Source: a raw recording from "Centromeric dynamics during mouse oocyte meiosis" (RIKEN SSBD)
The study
A collection of confocal time-lapses of mouse oocytes in meiosis, on SUMO, PIAS ligases, Sgo2 and PP2A at centromeres, and on centromeric cohesion.

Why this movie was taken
It is one of several recordings of oocytes expressing dominant-negative PIAS, PIAS(dn), tethered to kinetochores by fusion to CENP-C. Here the linker is, by its name, a non-cleavable Rec8 fragment, Rec8f(nc); companion recordings use a cleavable one. Left panel: fluorescence, with mNeonGreen on the fusion in green and H2B-mCherry (chromosomes) in magenta, as a maximum projection of 10 planes 2.6 µm apart, so depth is lost. Right panel: transmitted light, middle plane only. 0.119 µm per pixel, field 30 µm. 145 frames, about 5.58 min apart, 0 to 803.2 min; the meiotic stage at time 0 is not recorded. Six frames are missing and black. Whole-field jumps are probably the microscope re-centring on the chromosomes. Images are smoothed, gamma 0.8, with one fixed contrast per channel, so a weak channel may show mostly background; bleaching is uncorrected. The recording was not chosen for what it shows and may be uneventful.

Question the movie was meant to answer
The record states none. A reasonable one is: in an oocyte expressing this fusion, where and when is green signal visible, and how do the chromosomes' arrangement and position change over time, if at all?

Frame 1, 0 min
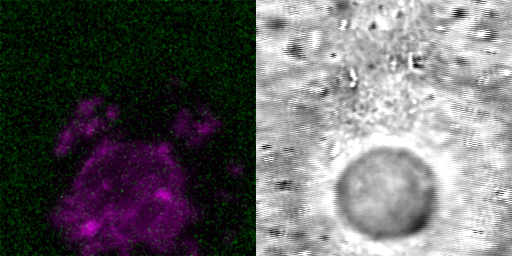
This is a fully grown mouse oocyte, whose homologous chromosomes are paired as bivalents. On meiotic resumption, the nuclear envelope breaks down, the nucleolus disassembles, and the bivalents condense and align on a spindle. At anaphase I, separase cleaves Rec8 cohesin along the arms, releasing homologues, while Sgo2-PP2A protects centromeric Rec8 so that sister chromatids stay together until meiosis II. PIAS ligases attach SUMO to target proteins. Here a dominant-negative PIAS is anchored to kinetochores through CENP-C, probably to disturb SUMO signalling there. The Rec8 linker is, by name, non-cleavable, so separase should not release the PIAS(dn), unlike in the cleavable companion.

The oocyte still appears to be in prophase I arrest, or close to its end. It retains one compact nucleolus, about 11 µm across, in transmitted light. H2B-marked chromatin wraps this nucleolus as a diffuse shell with two brighter foci, perhaps pericentromeric heterochromatin, and further clumps lie apart from it; no separate bivalents or spindle-like alignment are visible. The mNeonGreen fusion shows no kinetochore-like foci. Its channel is faint speckle, slightly weaker around the chromatin than in the surrounding cytoplasm, which fits a still-intact nucleus, although I cannot trace the envelope itself.

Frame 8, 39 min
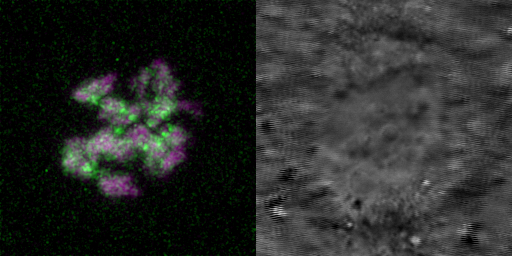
The oocyte has left prophase arrest and undergone germinal vesicle breakdown. A smooth nuclear outline, about 25 µm across, still surrounded the nucleolus at 6 and 11 min, supporting the earlier reading of an intact nucleus; by 22 min both were gone. Cdk1 activation probably drives this lamina and nucleolus disassembly. The chromatin shell then collapsed inward and, by 39 min, condensed into a compact cluster of thick bodies, likely bivalents, with no metaphase plate yet.

The mNeonGreen fusion reaches the chromosomes only after breakdown: it is faint on chromatin at 22 min, forms foci by 28 min and brightens by 33 min. This fits a largely cytoplasmic protein gaining access to kinetochores through CENP-C. By 39 min it also covers the chromosome bodies, perhaps through excess CENP-C or PIAS binding chromatin. Background signal falls meanwhile, consistent with recruitment from the cytoplasm, though an imaging change could contribute.

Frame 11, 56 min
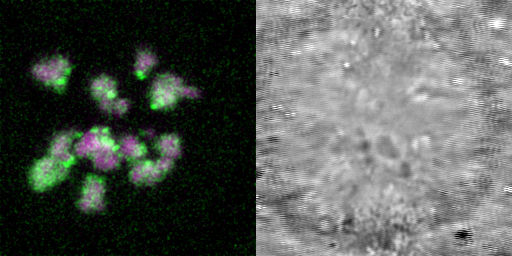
The oocyte is in early prometaphase, and its clustered chromosomes are dispersing. Between 39 and 56 min the cluster widens from about 16 to 20 µm in projection and gaps open, with more compact, separate bodies. I count fewer than the 20 bivalents expected, so some still overlap or clump, and no metaphase plate has formed.

In normal mouse oocytes, a microtubule ball assembles among the chromosomes after breakdown and moves them to its surface. That could drive this spreading, although microtubules are unlabelled. Several outer chromosomes carry their brightest fusion foci on the side facing the cluster's interior, as expected if telocentric kinetochores were drawn toward such a centre; the projection leaves this tentative.

The mNeonGreen fusion keeps loading: foci brighten on chromosome edges, and coverage of the bodies becomes uneven, strongest on one peripheral mass. This favours additional binding along chromatin beyond kinetochores, with no sign yet that it blocks chromosome movement.

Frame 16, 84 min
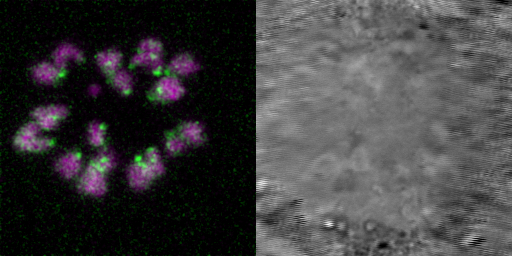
The bivalents have moved outward into a ring with an empty centre, the arrangement expected in early prometaphase before biorientation. The large central clump resolves into separate bodies from 73 min and its members shift to the rim, while the set widens from about 20 to 23 µm. Because a projection of a full shell should show chromosomes over its middle, the gap favours a belt seen roughly end-on. In normal mouse oocytes, such a belt forms as chromosomes move along the surface of the growing microtubule mass to the rim of the future equator (PMC12457643). Many fusion foci point inward, strengthening the idea of kinetochores facing a central spindle. One dim H2B body remains inside, perhaps a bivalent at the stack's edge.

The loading I described at 56 min has reversed: mNeonGreen fades along chromosome bodies from 61 min and loses over half its typical level there by 84 min, most clearly on the formerly bright peripheral mass. The foci keep their full contrast. Bleaching would dim both pools alike, so a weakly held arm-bound pool probably leaves while the kinetochore pool stays.

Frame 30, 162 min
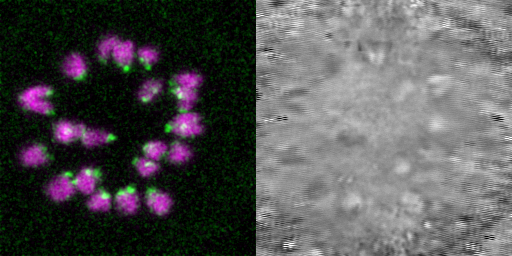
The oocyte holds its prometaphase belt, refining the bivalents within it rather than advancing to a metaphase plate. The ring becomes rounder but stays about 22 µm across. Bivalents keep shifting along and within it, while bodies shorten and separate until I count about 20, close to the expected set, suggesting continued condensation and resolved overlaps. Lasting about 2.4 h after nuclear breakdown, this is no clear delay, since normal prometaphase I takes hours.

Fusion foci now sit mostly on inner edges; one V-shaped bivalent points both arms, each tipped with a focus, inward. This strengthens the idea of kinetochores gathered on a central microtubule mass, probably with many side-on attachments. One dim interior bivalent shows foci at opposite ends at 134–151 min, then only one by 162, so no stable in-plane biorientation is evident.

mNeonGreen keeps fading from arms while its cytoplasmic background rises by 151–162 min. Bleaching alone cannot explain that; release from chromatin or new synthesis probably contributes. The dim H2B body disappears by 112 min, perhaps leaving the imaged depth.

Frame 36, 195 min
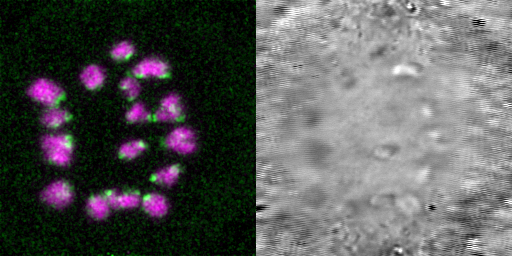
The oocyte remains in prometaphase I, with its bivalents changing places on the belt and no metaphase plate. One small bivalent crosses the cleared interior between 167 and 190 min, leaving the bodies on one flank and joining an inner file near the opposite flank by 195 min. An mNeonGreen focus leads at first. From 178 min two foci are visible, both on the side facing that flank, as expected if its kinetochores were pulled along microtubules without biorientation.

Another interior bivalent keeps foci at opposite ends from 173 to 195 min, along a nearly constant axis. This is the best candidate yet for biorientation, probably as the spindle becomes bipolar, but a single projected view cannot show tension. Most peripheral bivalents still face their foci inward.

The belt narrows from about 22 to 20 µm and loses its roundness. Several bivalents on one side become sharp in the transmitted plane, so tilting of the whole assembly could explain this as well as remodelling. The kinetochore foci persist without obvious loss.

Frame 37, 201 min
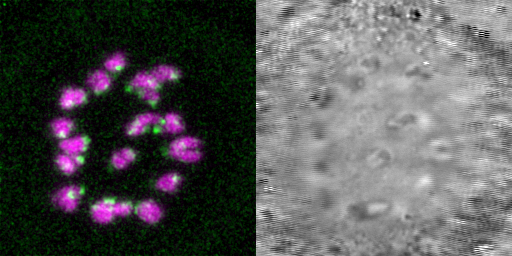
The oocyte remains in prometaphase I, and its belt is contracting unevenly as bivalents continue to reposition. Its width falls from about 20 to 18 µm in under six minutes, mainly because one flank moves inward, while its length hardly changes. This could be an early stage of gathering towards an equator as the spindle becomes bipolar, but tilting of the belt remains possible. A large mass on the moving flank resolves into two bodies with inward-facing fusion foci, so their kinetochores still probably face the central microtubules.

The interior bivalent I favoured for biorientation moves 1–2 µm and keeps two H2B lobes on a similar axis, but its end foci become weak and diffuse. That makes biorientation less certain, although a depth change could dim them. Near the opposite flank, an H2B body now looks elongated, with a focus at its free end and two bright foci beyond the other. It may be stretched by opposing pulls, or it may have rotated or overlapped a neighbour. Nothing here suggests homologue separation.

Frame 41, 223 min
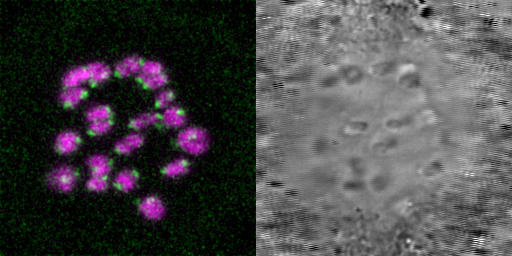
The oocyte remains in prometaphase I, but its belt is breaking up as bivalents enter the interior, and several now appear to share an axis. One interior bivalent crosses about 4 µm from one flank toward the other between 206 and 218 min, its strongest fusion focus trailing. Chromatin pushing or pulling on its less visible kinetochores could explain this. By 223 min bodies from the far flank and the adjoining rim lie further inside, leaving one outlier behind.

The interior bivalent I doubted at 201 min shows foci at both ends again at 206 and 218 min, on an unchanged axis. By 223 min at least three others near the rim have end foci on a roughly parallel axis. This strengthens the case for biorientation on an emerging bipolar spindle, though many attachments remain unclear.

The narrowing I reported did not last: width reaches about 17 µm, then returns to 19. The elongated body at 206 min separates into two by 212; overlapping bivalents explain it better than homologue separation.

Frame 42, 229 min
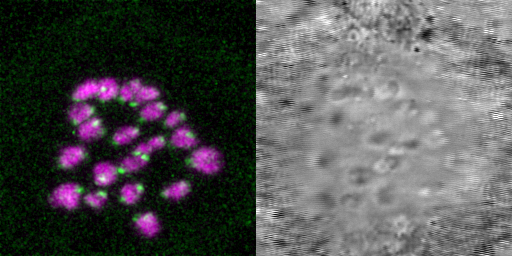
The oocyte remains in prometaphase I, but more bivalents now align with the shared axis I described, as expected if a bipolar spindle is pulling their kinetochores in opposite directions. At least five, inside and near the rim, show mNeonGreen foci at or near both ends on roughly parallel lines. The clearest interior one has strong foci at both ends, including a close pair beside its neighbour. One of that pair may belong to the neighbour, so they need not be sister kinetochores.

A two-lobed interior mass is replaced by two bodies about 4 µm apart, one beside the rim and one further inside with a focus at each end. My count is about 20, so two overlapping bivalents moving apart explains this better than homologue separation, though the tracking is uncertain.

The bivalents still spread over about 20 µm along this axis, and one outlier remains. Orientation is therefore running ahead of congression, with no metaphase plate yet.

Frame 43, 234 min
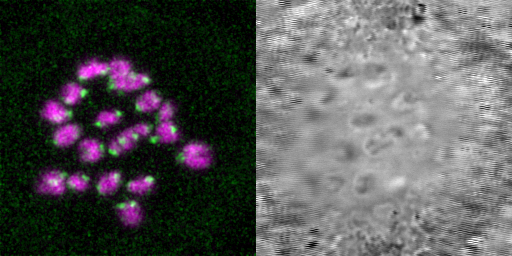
The oocyte remains in prometaphase I, and more of its bivalents appear bioriented, but they are still not gathering at an equator. The clearest is a lone interior bivalent, whose mNeonGreen foci, weak at 229 min, now stand out at both ends along the shared axis. A rim bivalent on one flank shows a similar pair, one focus just beyond the H2B body, perhaps a centromere pulled ahead of its arms.

The two central bivalents now overlap more, forming a straight file with four foci. Its total span shortens by nearly 1 µm, while pairing alternate foci gives two bivalents each holding about 3.3 µm between kinetochores. This supports my suggestion that the close foci belonged to neighbours, which are probably sliding past each other under opposing pulls.

Elsewhere orientation lags: the outlier keeps two foci on its inward side, and several rim bivalents show only one strong inward focus. Some shift inward and others outward by about 2 µm, leaving the spread near 20 µm.

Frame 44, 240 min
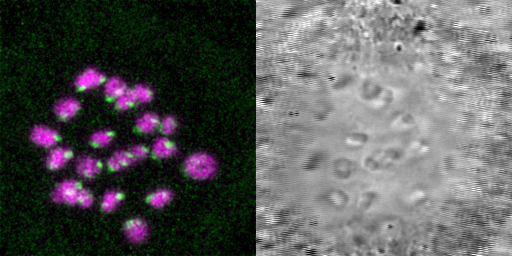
The oocyte remains in prometaphase I; most bivalents hold the shared orientation, but congression has not advanced. Two rim bivalents now show mNeonGreen foci more clearly at both ends, supporting continuing biorientation. Relative to the central bivalents, the large body at one lower corner moves about 2 µm inward against its neighbour. A bivalent on the opposite side moves about 2.5 µm outward, and its strongest fusion focus is now at its inner end, so it may have been pulled, pushed or turned. The overall spread widens to about 22 µm.

The lone central bivalent and the two-bivalent file both shorten by roughly 0.5 µm between end foci, so relaxed tension or a tilt in depth is possible. Inner foci in the file also draw together, which weakens my sliding interpretation: increasing overlap should separate them. The outlier stays apart with its foci no longer distinct, more likely through rotation than abrupt loss of CENP-C fusion.

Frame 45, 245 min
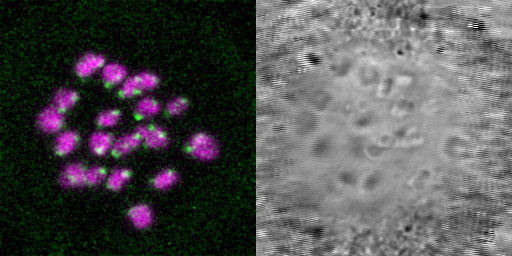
The oocyte remains in prometaphase I, but a few bivalents now move toward the centre along the shared axis, the first hint of congression among those that look bioriented. After discounting a shift of the whole set, a bivalent beside the central file moves about 2 µm inward, keeping its mNeonGreen end foci about 2.4 µm apart at the same tilt, as expected if opposing pulls became unbalanced or its arms were pushed. On the other side, an interior bivalent moves about 1.3 µm inward, but its bright focus changes position, so it probably also rotated.

The file's lower bivalent regains about 3.2 µm between end foci, and the pair spans more, so the shortening at 240 min was temporary: a tilt or brief relaxation. The outlier again shows an inward focus, supporting rotation over CENP-C fusion loss.

Congression remains local: a rim bivalent drifts outward against its neighbour, and the spread stays near 21 µm, with no plate.

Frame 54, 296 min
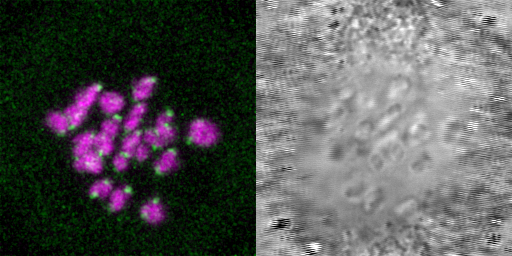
The oocyte remains in prometaphase I, but congression now extends beyond the few bivalents I described at 245 min. Much of the cleared interior fills as bivalents move inward, and their centres span roughly 12–13 µm along the shared axis instead of 14–15 µm. The set looked tighter at 268 min and had loosened again by 290 min, so bivalents are probably still oscillating; no plate has formed.

The shared axis also turns by about 20°, mostly between 268 and 290 min. The outlying bivalents shift in the same sense, suggesting that the spindle rotates or tilts with its chromosomes rather than each bivalent reorienting alone. Several bivalents now lie as parallel rods, some with mNeonGreen foci at both ends, supporting biorientation.

One file, about 5.5 µm long with a focus at each end, was wider at 290 min, so overlapping bivalents explain it better than homologue separation. Two outlying bivalents still have inward-facing foci, probably reflecting incomplete biorientation.

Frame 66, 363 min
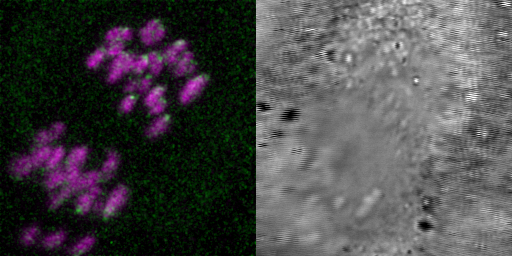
The oocyte has entered anaphase I: within the last 11 min its homologues separated, and two chromosome sets now lie about 16 µm apart along the shared axis. This confirms that the axis was a bipolar spindle and that most bivalents were bioriented. Cyclin B destruction and separase cleavage of arm Rec8 probably triggered it. It comes about 5.5 h after the fusion reached the chromosomes, against roughly 6.5–8 h in the companion recordings examined, so this oocyte divides early for its group.

Bivalents had gathered into a broad oblique band by 340–351 min, as the outlier on one flank joined it, but about three stayed off the band. The mouse oocyte checkpoint responds only weakly to a few misaligned chromosomes (PMC3898714). Those bivalents probably split where they lay: three bodies run ahead of one set, while about three trail behind the other.

mNeonGreen foci persist, many at leading ends, as expected for telocentric kinetochores pulled poleward. They had already faded well before anaphase, while H2B held steady from 262 to 346 min, and then lose only about a fifth of their contrast through separation, when H2B dims too. Kinetochores therefore show no abrupt loss of the fusion, which has not prevented homologue separation; sister cohesion cannot be judged here.

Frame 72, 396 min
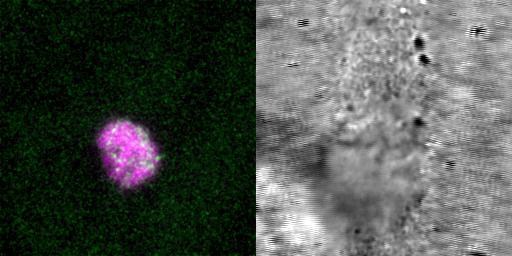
The oocyte has moved from anaphase I into a telophase-like state, in which one separated chromosome set packs into a single mass. The set from the upper pole shrinks from about 14 to 12 µm across by 368–374 min, then its chromosomes lose their individual outlines by 385 min. A trailing piece joins by 390 min, and the mass is about 8 µm across at 396 min. Falling Cdk1 activity probably makes chromosome surfaces more adhesive as spindle poles draw them together. H2B brightens at 390–396 min, consistent with closer packing; no nuclear outline or nucleolus is visible, so this need not be a re-formed nucleus.

The partner set is gone from 368 min, probably carried out of view by continued spindle elongation and re-centring. Whether the visible set belongs to the oocyte or polar body remains unclear.

mNeonGreen foci persist through separation, first along the poleward rim; by 390–396 min signal also covers the mass, rising faster than H2B, so fusion is probably rebinding chromatin. In two companion oocytes with the cleavable linker, kinetochore foci nearly vanish or fall to about a third around anaphase, then return. Retention here therefore fits a linker that separase does not cut, and the later return shows why foci at telophase alone would be no test.

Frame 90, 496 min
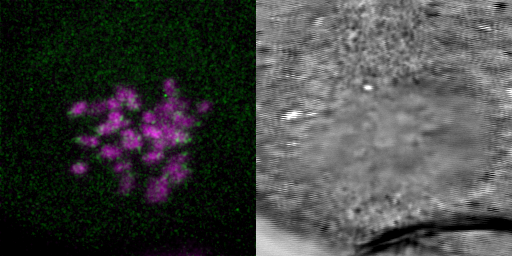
The oocyte has moved into a prometaphase II-like state, loosening its packed chromosome mass into separate bodies. The mass stays compact to 413 min, grows lobed by 429–446 min and flattens into a band with one protruding chromosome at 463 min. By 480 min one chromosome lies several micrometres clear of the band and others are leaving it; by 496 min they are scattered over about 17 by 14 µm. No nucleus or nucleolus appears between divisions, as is normal for oocytes, where Cdk1 activity rises again. A smooth, granule-poor zone widens around the chromosomes, probably an assembling spindle that excludes organelles and spreads them.

A second H2B mass repeatedly edges into view, by 485–491 min beyond a dark cell boundary. It is probably first-polar-body chromatin, so the visible set most likely belongs to the oocyte, settling the doubt I left at 396 min.

I count roughly 20–25 overlapping bodies, near the 20 sister pairs expected. However, scattering after a band could also follow early loss of sister cohesion, so this remains open.

mNeonGreen keeps coating the mass until about 435 min, then leaves it: relative to H2B it falls by more than half by 469 min, while the mass is still compact, so neither looser packing nor H2B dimming explains it. Oocytes with either linker show a similar rise and fall, so it is probably chromatin binding favoured while Cdk1 is low rather than linker cleavage. Weak foci remain on many bodies.

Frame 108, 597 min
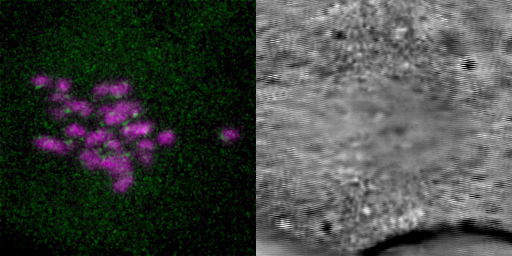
The oocyte stays in a prometaphase II-like state: its chromosomes keep reshuffling without building a metaphase II plate, about 4 h after anaphase I. Imaged normal mouse oocytes completed this congression roughly 2.5 h after anaphase I onset (PMC6680117). The set opens into a ring at 513 min, spreads widely at 530, tightens partly at 547–563 and loosens again by 580. At 586–591 min chromosomes reach out on both sides of a central group, over about 27 µm; at 597 min the main set spans about 17 µm, excluding one chromosome roughly 7 µm further out.

The smooth, granule-poor zone is now an elongated band, roughly parallel to the nearby polar-body boundary, and chromosomes scatter along it. This fits a spindle lying along the cortex whose chromosomes move poleward without stable biorientation.

I count about 25–28 bodies at 530 and 591 min, more than 20 sister pairs, which strengthens the case for early loss of sister cohesion. Resolved sister arms could inflate the count, and faulty kinetochore attachment could also prevent alignment.

mNeonGreen foci remain but fade slightly against a rising cytoplasmic background, suggesting partial release, bleaching or new synthesis.

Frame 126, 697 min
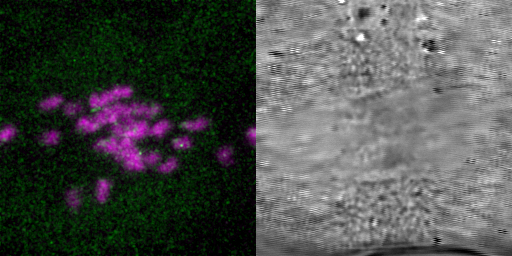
The oocyte still makes no metaphase II plate, but it now sorts its chromosomes into a central group and a scattered minority on both sides. By 602–614 min a core stands as a column across the smooth, probably spindle-containing zone, with outliers along the zone; it loosens around 619–630 min but persists and broadens from 647–664 min. By 697 min the core spans about 11 by 10 µm, with many rods roughly parallel to the zone's long axis. About ten bodies remain outside, and the most distant lie nearly 29 µm apart, at opposite field edges, so the true spread may be larger.

The core may hold sister pairs pulled from both poles, while single chromatids or wrongly attached pairs stay near the poles. At 630 min I count only about 20–24 bodies, but overlap hides some, so this neither reinforces nor refutes my case for early cohesion loss; pairs with faulty attachment fit too. The persisting core and uneven outliers argue against a coordinated anaphase II.

mNeonGreen foci are few and close to background, too weak to show kinetochore orientation or cleavage of the fusion.

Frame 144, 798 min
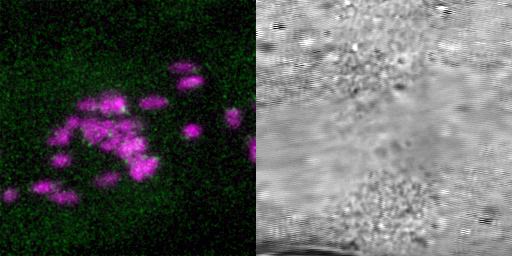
The oocyte ends the recording without a stable metaphase II plate, over 7 h after anaphase I, but its core keeps adopting a plate-like shape. At 731 and 781 min the core spans about 11 µm across the smooth zone and 7–8 µm along it. By 798 min the zone is tilted and the core is an oblique band roughly perpendicular to it, which strengthens the case for a bipolar spindle aligning some chromosomes.

About ten bodies still lie outside, up to nearly 29 µm apart. Their balance shifts: most are on one side at 747 min, but both sides are well populated at 764 and 781. This fits chromosomes moving between poles and equator rather than anaphase II.

Some outliers look two-lobed at 731–781 min, as expected for sister pairs, so not all need be single chromatids; overlap remains possible. A few weak mNeonGreen foci persist, some at outward-facing chromosome ends at 764 min, hinting at poleward pulling, but too few to establish attachment or cleavage.

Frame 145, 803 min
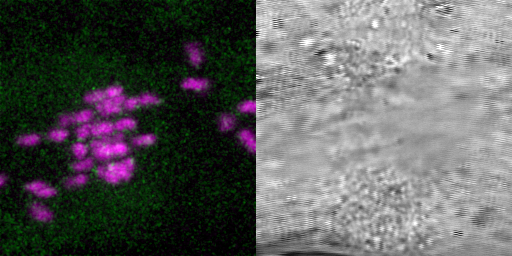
The oocyte still forms no tight metaphase II plate at the end of the recording, and its core remodels within six minutes. The oblique band I described at 798 min loosens into stacked, roughly parallel rods along the smooth zone's axis. The core still spans about 11–12 µm across the zone, so it is keeping an equatorial position without settling into a compact plate. This rearrangement and the shared rod direction fit a bipolar spindle with active but unstable attachments.

One outlier may have moved about 5 µm into the core, while others have shifted but remain on both sides, again arguing against coordinated anaphase II. I count roughly 25–28 bodies, which revives the case for early sister cohesion loss, although overlap and resolved sister arms leave it unproven.

A few weak mNeonGreen foci remain, some at rod ends. The non-cleavable linker did not block homologue separation. Two other oocytes with the same fusion keep compact metaphase II sets, probably plates seen end-on, whereas two with the cleavable linker stay loose or leave outliers. The failed plate is therefore not a constant result of this fusion, and with so few oocytes and no PIAS(dn)-free control it cannot be assigned to it.

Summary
Oocyte meiosis depends on kinetochores attaching bivalents to opposite spindle poles, and on stepwise cohesin removal that releases homologues first and sisters later. This oocyte began in prophase arrest and broke down its nucleus between 11 and 22 min. The mNeonGreen fusion then reached the chromosomes, forming kinetochore foci by 28 min and coating the arms until about 61 min. From 84 min the bivalents occupied a prometaphase belt, kinetochores mostly inward, probably around unlabelled microtubules. By 223–245 min many had foci at both ends on a shared axis, suggesting biorientation. Congression followed unevenly, giving a broad band at 340–351 min with about three bivalents still off it. Homologues separated within the 11 min before 363 min, and the retained set was compact by 396 min. The fusion coated this mass until about 435 min and then left it. By 496 min the chromosomes had scattered without re-forming a nucleus. A partial core was present from about 602–614 min, but about ten chromosomes stayed outside at 697 min and many were still outside at 803 min, with no stable metaphase II plate.

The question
The movie answers this largely for meiosis I. The fusion has no chromosomal foci at 0 min, marks kinetochores from 28 min, stands out at 195 and 240 min, fades before anaphase and persists through it. The chromosomes go from belt (195) to shared orientation (240), separation (363), compaction (396) and persistent scatter (496–803). Late localisation is unclear: foci are few and near background at 803 min, and bleaching and release cannot be separated there. Companion recordings help with cleavage: around anaphase, foci nearly vanish or fall to about a third in two oocytes with the cleavable linker, but lose only about a fifth of their contrast here, as expected if separase does not cut this linker. The non-cleavable linker did not prevent homologue separation. No recording reports SUMO signalling, and none examined lacks PIAS(dn), so its effect cannot be isolated.

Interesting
1. Metaphase II alignment fails for over 7 h after anaphase I. The failure is clear; its cause is not. It is not constant for this fusion, since two other non-cleavable oocytes keep compact sets, although an end-on view could hide poleward outliers. Counts of 25–28 bodies (530, 591, 803 min) suggest early sister separation, but lower counts in other frames and two-lobed outliers allow intact pairs with faulty attachment. Kinetochore counts in chromosome spreads, with Rec8 and Sgo2 staining, would distinguish these.

2. Anaphase I starts with about three bivalents off the band, about 5.5 h after the fusion reached chromosomes and earlier than in the five companions examined (about 6.5–8 h). The misalignment is fairly certain in projection, but the oocyte checkpoint responds weakly to a few misaligned chromosomes (PMC3898714), so a weakened checkpoint is only a guess from one oocyte. Timing against controls, with securin and Mad2 reporters, would test it.

3. The fusion coats chromosomes twice: after nuclear breakdown, fading from about 61 min while kinetochore foci keep their contrast, and again after anaphase I, leaving by about 469 min. Bleaching alone cannot explain either loss. Both coatings come when Cdk1 is probably low or still rising, and oocytes with either linker repeat the second, so cell-cycle control of a weakly held chromatin pool is a reasonable guess. FRAP at arms and kinetochores, Cdk1 inhibition, and a CENP-C fusion lacking PIAS(dn) would test it.

